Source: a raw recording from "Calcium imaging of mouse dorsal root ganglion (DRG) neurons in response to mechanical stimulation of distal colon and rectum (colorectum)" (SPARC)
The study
Mouse colorectum, spinal nerves and attached dorsal root ganglia (DRG, T12 to S1) are kept alive ex vivo. The collection was made to characterise and locate neurons responding to mechanical (distension, mucosal shear) and chemical stimulation of the colorectum.

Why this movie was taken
One recording of many, not chosen for what it shows. It films an S1 DRG of mouse 20200206 (female, 16.7 weeks, saline group) by widefield. VGLUT2 sensory neurons express GCaMP6f (brighter when calcium rises). The stimulus, read from the file name, is fluid flow along the colorectal lining; onset times are not recorded. Only a small share of a ganglion's neurons serve the colon. Top: fluorescence, reduced in size. Bottom: same field, aligned, rise over baseline relative to surroundings (black none, white 4%), lightly smoothed in space and time; it hides field-wide changes, and focus shifts, movement or debris can light it up. Rings or crescents appearing when tissue shifts are probably dust. 175 frames, listed as 0 to 34.8 s (one in 12 of 2100 kept, so brief events may be missed); the record's frame rate and pixel size do not fit this file. Scale unknown.

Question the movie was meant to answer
Do any neurons in this ganglion change their calcium signal during mucosal shear, and if so where and when?

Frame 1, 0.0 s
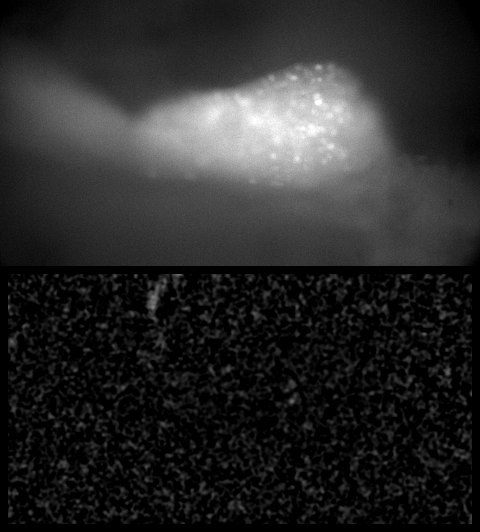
The S1 ganglion is at or near rest: its sensory neurons hold baseline calcium, with no clear response yet. Individual VGLUT2 cell bodies stand out as bright GCaMP6f dots, crowded toward one end of the ganglion and along its edges. The rest glows diffusely, probably from deeper, out-of-focus somata and axons, and the ganglion tapers into a paler trunk, a root or spinal nerve. A bright soma here is not necessarily an active one, because resting brightness also depends on how much indicator the cell holds and on focus.

Each DRG neuron sends one axon branch to the periphery and another to the spinal cord. In colorectal afferents generally, mechanical force on the endings opens mechanosensitive channels. Spikes then travel to the ganglion and invade the soma, where voltage-gated calcium channels admit the calcium that GCaMP reports. Fluid shear along the mucosa tests which cells do this; few are expected, since most S1 neurons serve other targets.

In the rise-over-baseline map, two faint adjacent spots fall within the soma cluster, possibly slight calcium elevation but barely above noise. The stronger streak lies in the bath outside the ganglion, so it is probably drifting debris, not a neuron.

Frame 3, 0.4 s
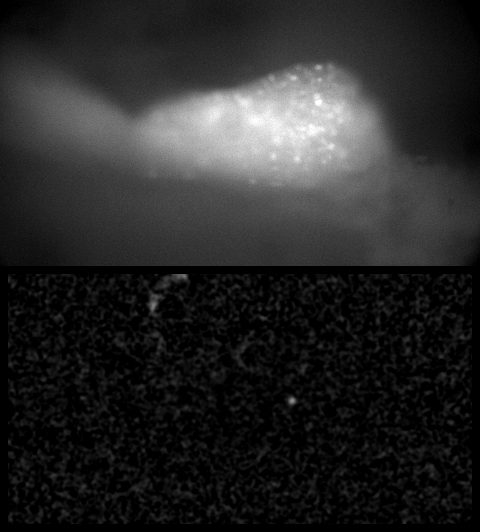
One sensory neuron in the soma cluster now appears to hold slightly raised calcium: the lower of the two faint spots noted earlier persists in the same place and strengthens to a compact, soma-sized signal, a rise of perhaps 2–3%. Its upper neighbour fades into the noise, so that one was probably not a response.

A small rise confined to one cell is what a few spikes invading its soma could produce, with GCaMP6f reporting calcium entry through voltage-gated channels. Whether shear drove them is unknown, because flow onset is not recorded; spontaneous firing, or a slight shift of a bright soma, could look similar. The other neurons show no clear change, so there is no sign of broad recruitment.

The bath streak changes shape but stays roughly in place, so "drifting" was too specific. With the new faint crescent at the ganglion's margin, it more likely reflects dust and slight tissue movement than calcium.

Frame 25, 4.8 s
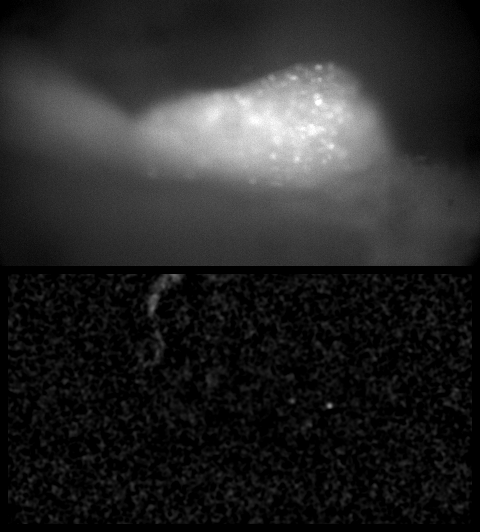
The first neuron's calcium rises and falls, and a second sensory neuron in the soma cluster now joins in. The first cell dims by 1.8 s, recovers to its brightest, about 3.5%, near 3.2 s, then sinks to about 1% by 4.8 s. The second, a short distance away toward the ganglion's broad end, emerges at 3.6–3.8 s and is now the stronger signal at about 2%.

A fall and renewed rise in one soma suggests intermittent spiking: calcium enters with each burst and is pumped out or buffered between them. The ganglion holds its position throughout and the two cells end by changing in opposite directions, so a tissue shift is an unlikely cause. They also suggest separate firing rather than one synchronous volley. Whether this is ongoing activity or afferents responding to shear with different delays cannot be told without the flow onset.

A much weaker rise near the upper margin, about 1% from 2.8 to 4.4 s, may be a third cell. Elsewhere no local response shows, so activity remains sparse.

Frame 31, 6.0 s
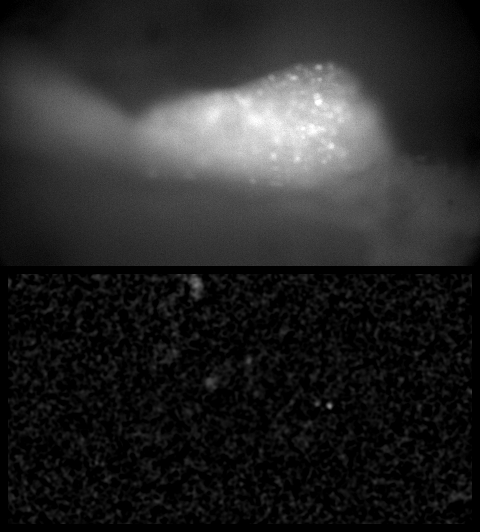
The second neuron, toward the broad end, is holding its calcium up: its soma stays at about 1.4–2% throughout these 1.2 s, while the first neuron keeps clearing and nears the noise by 6.0 s. GCaMP6f signals from a few spikes usually decay within about a second, so a plateau this long probably means continued firing, though slow calcium clearance could also hold it up.

At 5.8 s the whole ganglion, still until then, shifts by a small fraction of a soma's width. By 6.0 s small spots appear beside the second neuron and near the upper margin, and a blurred patch in the ganglion's middle, creeping up since about 4.2 s, becomes clearer. Movement could light such signals, so they need to persist before they count as recruited afferents, although the patch began before the shift. A small tug on the ganglion is also what starting flow in the attached colorectum might cause, so 5.8 s is a candidate for stimulus onset, though a guess.

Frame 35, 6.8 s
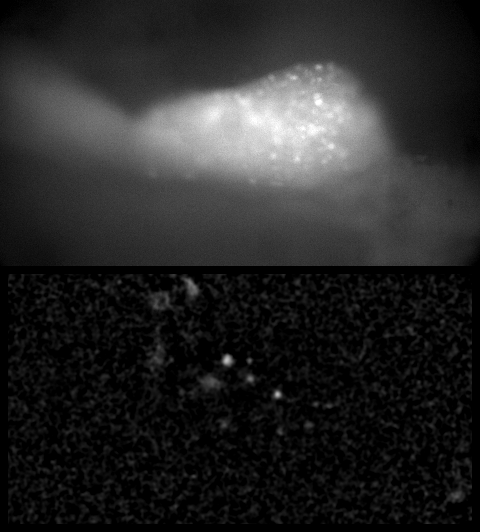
Several more sensory neurons now raise their calcium together, the first sign of wider recruitment, less than a second after the ganglion shifted. From 6.0–6.2 s compact signals emerge in the ganglion's middle and at the inner edge of the soma cluster. The two strongest, one near the upper margin and one at the cluster's edge, climb steadily to 6.8 s, while a third between them rises and levels off. A smaller one at the upper margin, beside the strongest, holds near 1.4%, and fainter spots lower down are too weak to count.

Steady growth over more than half a second is what calcium building up during repeated spiking could look like. Meanwhile the second neuron falls below 1%, so the cells are not changing in step.

The ganglion is still jolting slightly, but other resting somata hardly change, which favours calcium. In two other shear recordings of this ganglion, the upper-margin and inner-edge sites also brighten within about a second of a similar small shift. That makes a response to flow onset plausible, though the shift is not a recorded stimulus mark.

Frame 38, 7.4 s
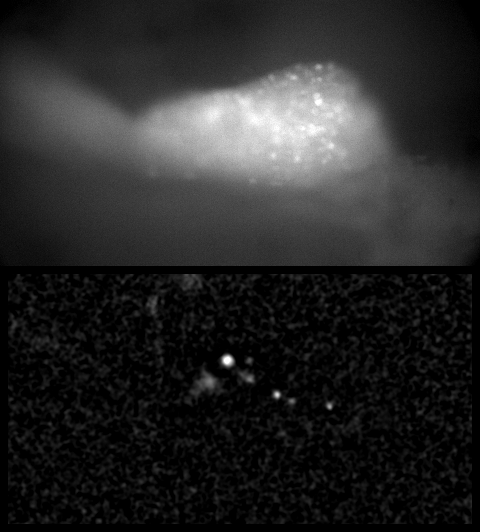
The neuron near the upper margin is now giving the strongest response so far. Its calcium passes the top of the map's range, 4% over baseline, by about 7.2 s, and in the fluorescence itself it is still climbing, to about 8% at 7.4 s. GCaMP6f rises much faster than this after a single spike, so a climb lasting over a second probably reflects calcium adding up over a train of spikes, although temporal smoothing stretches it somewhat. The ganglion jolts briefly around 7.0–7.2 s, but the climb neither starts nor stops with that jolt, which favours calcium over movement.

The cell at the cluster's inner edge levels off near 3%. From 7.0 s the weaker cell beside it appears; this is the first neuron of the opening seconds, firing again. Deeper in the cluster the second neuron, toward the broad end, also resumes by 7.2 s. The central patch spreads slightly toward the trunk, perhaps from blurred deeper somata or axons, while the faint lower spots disappear.

Recruitment thus stays selective, with unequal strengths and onsets, as a few afferents driven by shear might show.

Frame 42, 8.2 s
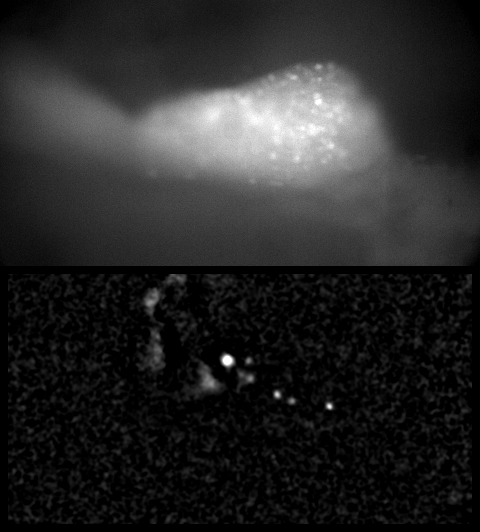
The recruited sensory neurons keep their calcium raised, and the active group hardly grows. The neuron near the upper margin stays at the map's ceiling, but its fluorescence goes on rising, from about 8% to 10%, so it is probably still firing and adding calcium faster than it is cleared. The second neuron, toward the broad end, strengthens to about 3.5% by 8.2 s, while the inner-edge cell holds steady near 3%. The cell beside that one, the first neuron, dips near 7.8 s and roughly doubles by 8.2 s, perhaps a fresh short burst.

Dust in the bath strengthens again from 7.6 s, and the ganglion begins a slow drift from about 8.0 s. Yet the compact somata keep their places and other resting somata barely change, which favours calcium. The central patch instead changes shape, losing some of its spread toward the trunk, so tissue motion may shape it, and the spread I attributed to deeper somata or axons is doubtful.

Sustained signals would suit afferents under steady shear, but that remains a guess.

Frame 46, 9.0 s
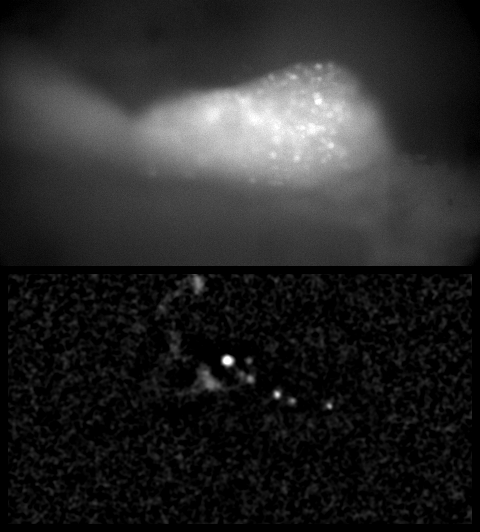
The active sensory neurons begin to part ways: one loses calcium while the others mostly hold theirs. The second neuron, toward the broad end, peaks near 3.8% at 8.4 s and then dims, clearly weaker at 2.4% by 9.0 s. That is what slower firing would look like, as pumps and buffers remove calcium faster than spikes admit it.

The inner-edge cell stays steady near 3.3%, and the first neuron beside it changes little. The neuron near the upper margin tops out in the fluorescence at about 10–11% near 8.4 s and then sags only slightly, so entry and removal of calcium are now about balanced there. No new neuron joins.

The dust fades by 8.8 s and reappears displaced at 9.0 s as the ganglion drifts, while these somata keep their places and change in different directions, which strengthens the case for calcium in them. The central patch also outlasts that change, though it dims a little, so an out-of-focus active soma remains possible.

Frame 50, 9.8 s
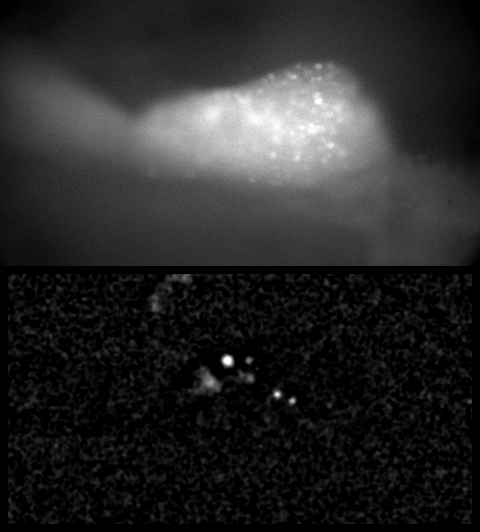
The second neuron, toward the broad end, has slowed or paused its firing, and most of its calcium is cleared. Its signal keeps falling from 2.4% at 9.0 s to about 0.8% by 9.8 s, low but not fully at baseline. That pace fits pumps and buffers clearing calcium once spikes cease, with the indicator's own decay and temporal smoothing adding delay.

The first neuron, beside the inner-edge cell, instead brightens from 9.6 s to about 2.6% at 9.8 s, perhaps from a few new spikes. The inner-edge cell stays at its earlier level, and the neuron near the upper margin remains above the map's ceiling, declining only slightly in the fluorescence itself. Two dimmer signals between these cells also persist, as does the central patch, while the dust near the margin fades. A single tissue shift therefore explains the pattern poorly, although the ganglion is still drifting.

One cell pausing while others hold suggests individual firing patterns or adaptation rates; the end of a shared stimulus would more likely quiet them together.

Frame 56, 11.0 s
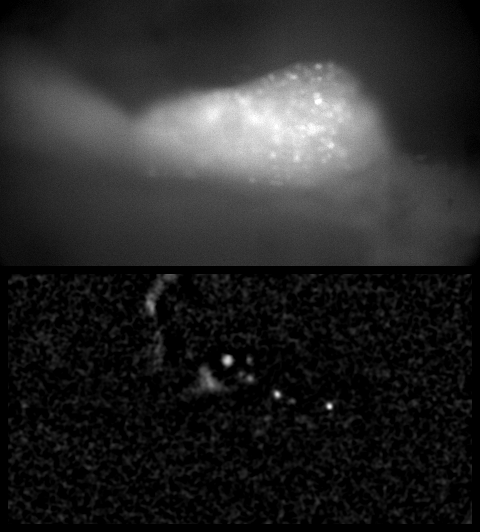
The responding neurons are changing over: the second neuron, toward the broad end, regains calcium as two others lose it. Its soma signal climbs from under 1% at 10.0 s to become one of the brightest, about 3.5%, by 11.0 s, a gradual rise that probably reflects repeated spikes. It lies where it faded at 9.8 s, so this is the same cell firing again rather than a newly recruited afferent.

The neuron near the upper margin drops below the map's ceiling from about 10.0 s, falling in the fluorescence from about 9% to 6%, then nearly levels off, still well above baseline. Slower firing, from adaptation for example, would do this, as would incomplete calcium clearance. The first neuron stays bright to about 10.0 s, then fades to about 1% by 11.0 s, consistent with a short burst ending, while the inner-edge cell beside it holds.

The ganglion is at its furthest displacement near 10 s, dust strengthens from 10.4 s and the central patch changes shape, so some movement is present. The compact somata stay in place and change in opposite directions, and other resting somata hardly change, which favours separate calcium responses.

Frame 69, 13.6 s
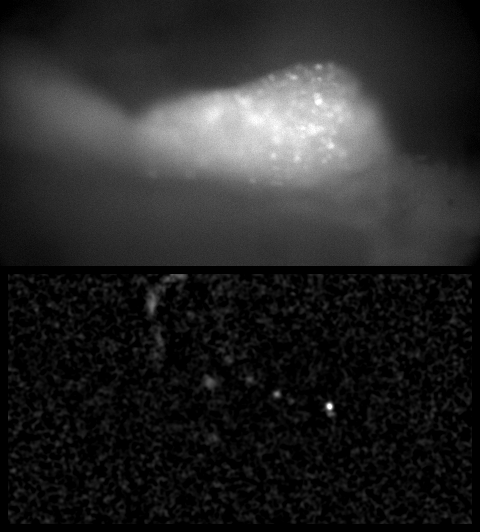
The group of sensory neurons recruited around 6–7 s is now losing its calcium, while the second neuron, at the broad end, gains more. The neuron near the upper margin falls fastest between 11.4 and 11.8 s and is below 1% on the map by 13.6 s; the small cell beside it reaches noise by 13.2 s. The inner-edge cell holds near 3% until 12.6 s and then fades, and the central patch dims slowly. The first neuron brightens again to about 2.4% at 12.0 s, then fades, probably another brief burst.

Falling firing, with pumps and buffers clearing calcium over a couple of seconds, would explain this. The ganglion slides back between about 11 and 12.6 s, but the inner-edge cell keeps its level through that slide and drops afterwards, so movement explains the decline poorly. The ganglion stops short of its position before 5.8 s; if that offset marks continuing flow, adaptation is likelier than the end of the stimulus.

The broad-end neuron dips at 11.6 s, then climbs to the map's ceiling by 12.8 s, suggesting renewed firing on its own schedule. A faint spot touching it, on a bright resting soma, may be a neighbour.

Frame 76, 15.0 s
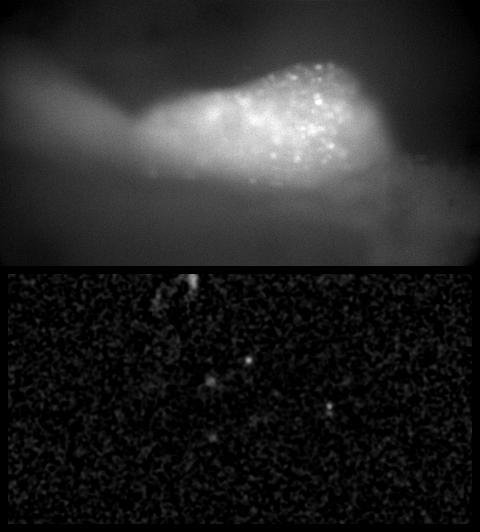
A smaller upper-margin neuron resumes firing as the broad-end neuron and the last cells of the earlier group lose calcium. Its soma lies beside the fading strongest responder, slightly toward the soma cluster, where a weaker signal held from 6 s until about 13 s. After a brief gap it emerges at 13.8–14.0 s, is clear by 14.2 s at about 2% and then holds, as a short spike train might produce. It is thus a second episode in one of the cells recruited earlier, now stronger than before.

The broad-end neuron stays at the map's ceiling until about 14.2 s, then falls by half by 15.0 s, suggesting that firing slowed or stopped and calcium is being cleared. The spot touching it fades much less, so it is probably a separate neighbour. The inner-edge cell nears the noise.

Dust reshapes by 14.4 s, but the ganglion itself keeps its position, which favours calcium in these somata. This staggered turnover looks less like one shared volley, though afferents with different delays or spontaneous firing remain possible.

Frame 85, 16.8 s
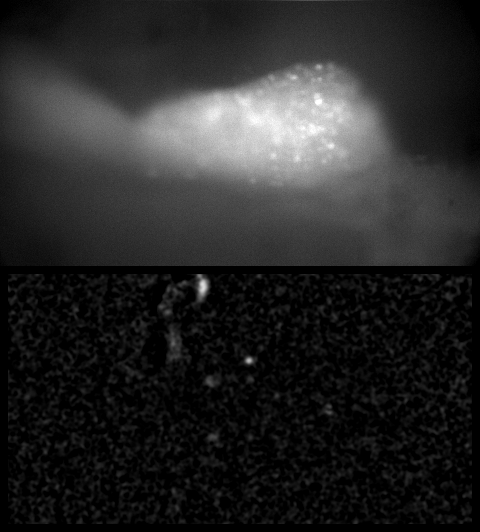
The smaller upper-margin neuron fires on, with calcium sagging and then rising again. Its soma signal dips from about 2.3% to 1.6% at 15.6 s, then climbs from 15.8 s to its brightest, about 2.8%, at 16.6–16.8 s. Partial clearance between spike trains would produce this.

The broad-end neuron brightens to about 2.6% around 15.6–15.8 s, then fades to about 1% by 16.8 s, consistent with one short burst followed by clearance. The spot touching it changes much less, staying between about 1% and 1.5%, so the two need not be one cell; it sits on a separate bright resting soma.

The dust in the bath strengthens and lengthens toward the ganglion by 16.8 s. The ganglion, however, keeps its position, so tissue movement is unlikely to explain the upper neuron's late brightening. The central patch and a faint spot near the lower margin stay roughly level, and no broad recruitment follows. Activity remains sparse and staggered, with no clear tie to shear.

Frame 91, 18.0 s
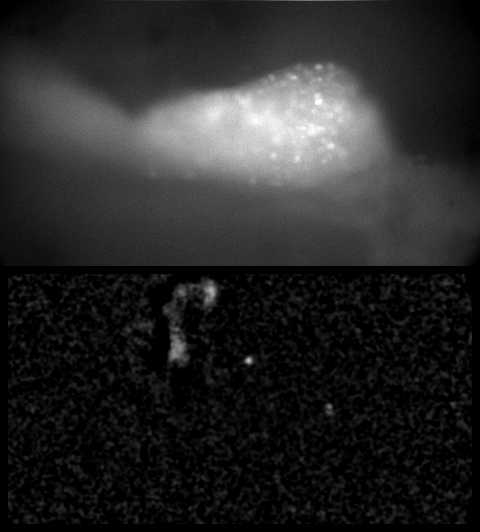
The smaller upper-margin neuron keeps its calcium raised, while the broad-end neuron fires another short burst. The upper soma stays bright and compact throughout, between about 2.2% and 2.7%, so its rise is probably a longer spike train rather than a short burst, or its calcium clears slowly. The broad-end neuron falls almost to noise around 17.2 s, then rises from 17.6 s to about 1.7% at 17.8 s. The spot touching it stays near 1% through both changes, which suggests a neighbour with its own slower signal rather than one soma moving.

Just below the upper soma, one of the dimmer cells of the 6–13 s group brightens briefly to about 1.2% at 17.4 s, perhaps a few spikes.

The central patch falls to about 0.6% by 17.2–18.0 s and the faint spot near the lower margin fades more slowly. Calcium clearance in blurred somata could explain this. The dust strengthens at the ganglion's edge from 17.8 s, but the ganglion itself does not move. With only these few sites active, nothing suggests a fresh shared response to shear.

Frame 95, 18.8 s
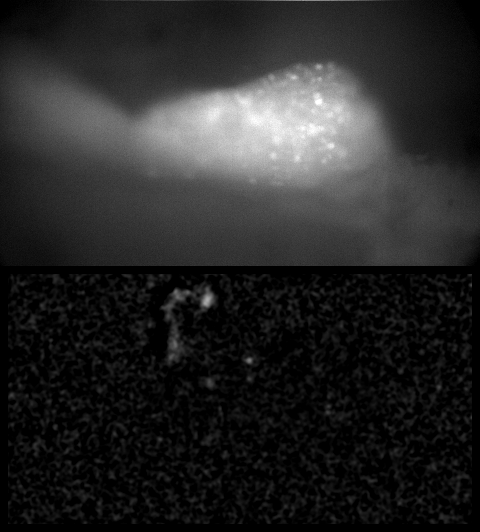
The smaller upper-margin neuron is now losing calcium, and the broad-end neuron's renewed burst has ended. The upper soma dims mainly between 18.0 and 18.4 s, then levels off near 1.6–1.8%, well above noise. Its spike train has probably slowed or stopped, with pumps and buffers still clearing the calcium that remains. The broad-end neuron falls from about 1.6% to 0.7%, consistent with only a short burst, and the spot touching it sinks to about 0.5%.

A weak, blurred signal returns in the ganglion's middle from 18.2 s, reaching about 1% by 18.8 s, and a fainter spot strengthens just below the upper soma from 18.6 s. That spot lies where one of the dimmer cells of the 6–13 s group was, so it is probably that neuron firing weakly again; the blurred signal could be a deeper soma.

The dust nearby is reshaping and thinning, but the ganglion keeps its position, so movement is an unlikely cause of these changes. Neither weak signal is strong enough to count as recruitment, and no shared response to shear appears.

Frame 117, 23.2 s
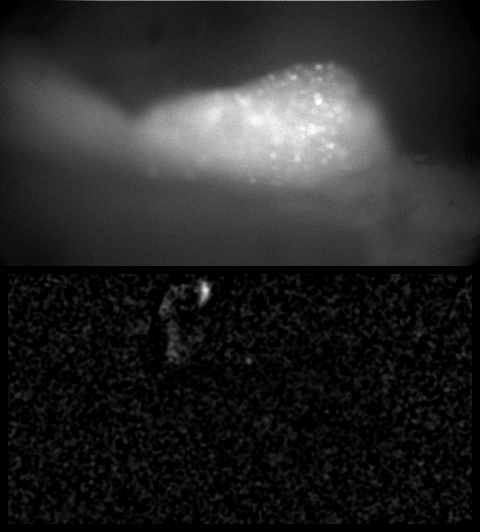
The ganglion is falling nearly silent, apart from brief renewed activity in a few cells already seen. The smaller upper-margin neuron's calcium falls to about 1% by 19.4–19.6 s, is high again at 20.8–21.0 s, is almost gone by 22.2 s and returns weakly at 23.2 s. A rise cleared in about a second suits a short spike burst, unlike its longer rise around 17–18 s. The spot just below it persists to about 22.6 s and matches or exceeds the upper soma when that cell is dim, so it is a separate neuron, one of the dimmer cells of the 6–13 s group.

The first neuron, beside the inner-edge cell, fires a small burst, rising to about 1.2% at 19.6 s and clearing slowly by about 21 s. The broad-end neuron does the same at 21.0–21.2 s, and a weaker site on the cluster's outer side rises at 21.6–21.8 s.

The central patch fades out by about 20.4 s. The dust stays strong throughout while the ganglion lies still, so neither follows these changes. Intermittent firing without joint recruitment could be spontaneous or a weak response to shear.

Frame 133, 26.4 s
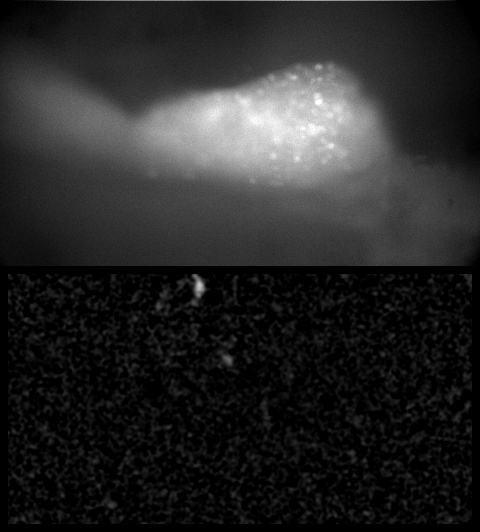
Activity narrows to two neighbouring neurons along the upper margin and one brief burst at the broad end. The smaller upper-margin neuron raises its calcium to a peak near 24.2 s, then sinks toward noise by 25.0 s, as after a few more spikes. The site just toward the trunk flickers first at 23.4–23.6 s, becomes clear at 24.8–25.2 s, dims by 25.8 s and returns at 26.2–26.4 s. Short bursts, with pumps and buffers clearing calcium between them, would explain this.

This trunk-side signal has the same place and breadth as the strongest responder of 7–10 s, so it is very probably that cell firing again, at about a quarter of its earlier rise. Its soma looks broad and blurred in both episodes, as a large or slightly deeper cell would.

The broad-end neuron also rises for about a second, peaking at 23.8 s. The ganglion keeps its position throughout, which favours calcium in all three. The turn-taking suggests independent firing, with no evident link to shear.

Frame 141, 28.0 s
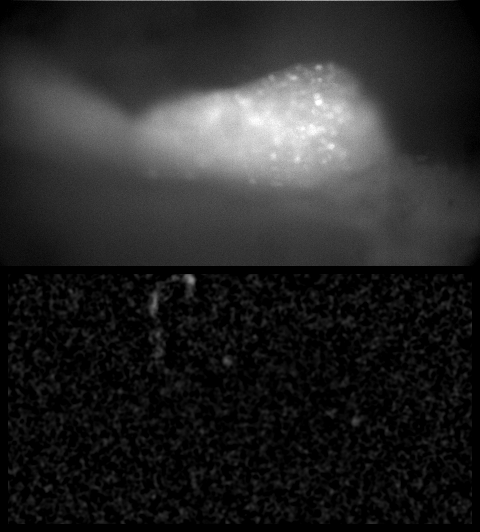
The trunk-side upper-margin neuron fires a little longer, then begins to quieten, just as the ganglion starts to move back. Its soma holds raised calcium from 26.4 s, brightens to its peak at 27.2–27.4 s, about 2% on the map, then falls by half by 28.0 s. A few added spikes, followed by pumps and buffers clearing the calcium, would produce this.

Another site, faint from about 26 s, becomes clear at 27.2 s on the outer side of the soma cluster and persists to 28.0 s at about 1%. It lies several soma widths from the broad-end neuron, so it is a different cell.

From 27.4 to 28.0 s the ganglion shifts back nearly to where it stood before 5.8 s. If the offset marked flow through the colorectum, this is where the flow stopped, although that is an inference. The shift could contribute to the first soma's dimming, but its rise and the second site's onset came before it. With only two weak signals, there is no joint response at this point, either to the shift or to shear.

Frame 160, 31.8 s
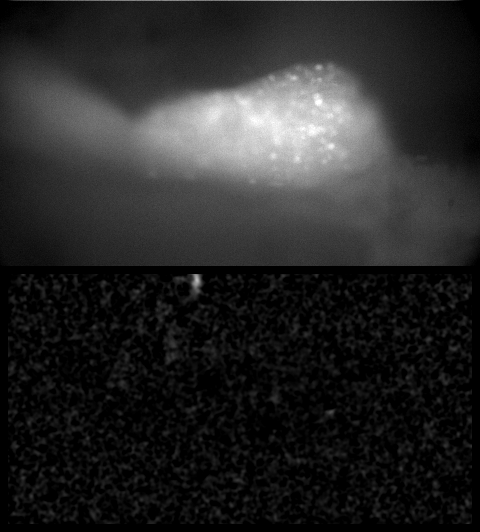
The trunk-side upper-margin neuron has probably stopped firing, and only weak activity remains in the soma cluster. The upper soma, already fading at 28.0 s, sinks into noise by about 29 s, as expected once pumps and buffers clear calcium after its last spikes. The site on the cluster's outer side keeps its raised calcium longer, brightening modestly to about 1.5% at 29.2 s, then dims and is gone by about 31.2 s. A few extra spikes followed by clearance would explain this.

The inner-edge cell rises weakly, under 1%, for about a second around 30.6 s, perhaps a few spikes. A small signal at the spot touching the broad-end neuron stays near 0.6–0.8% throughout and reaches about 0.9% by 31.8 s, while the broad-end neuron itself is silent. It lies on a bright resting soma, which makes it probably a separate cell; slow firing or a slow drift in resting calcium could both raise it.

The ganglion settles by about 28.6 s and then stays still. With no joint recruitment or lasting strong response, nothing here ties the activity to shear.

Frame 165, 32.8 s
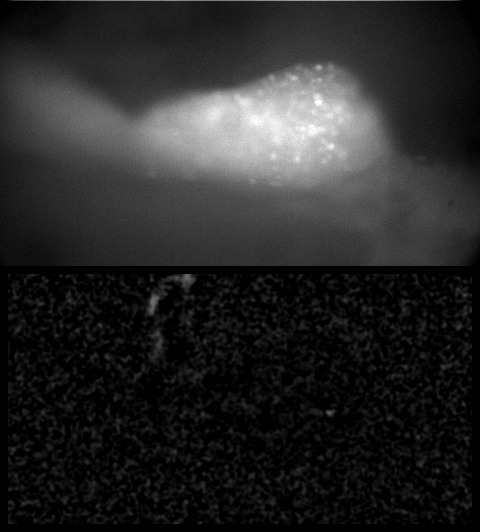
One sensory neuron in the soma cluster may be firing weakly while the rest of the ganglion stays quiet. The small signal touching the place of the broad-end neuron persists for the full second, rising from about 0.9% to 1.2% by 32.4–32.8 s, while the broad-end neuron itself stays at baseline. A few spikes spaced closely enough that pumps and buffers do not clear the calcium between them could produce such a low, lasting rise.

Its persistence makes chance noise less likely. It sits on a bright resting soma, where a tiny shift could leave a lasting sliver of signal, but the ganglion is still and the whole soma brightens rather than one edge at the expense of the other. Movement is therefore a poor explanation, although a slow change in resting calcium or focus remains possible.

The upper-margin neurons and ganglion middle show no renewed response. A single weak site gives no evidence of a response to shear.

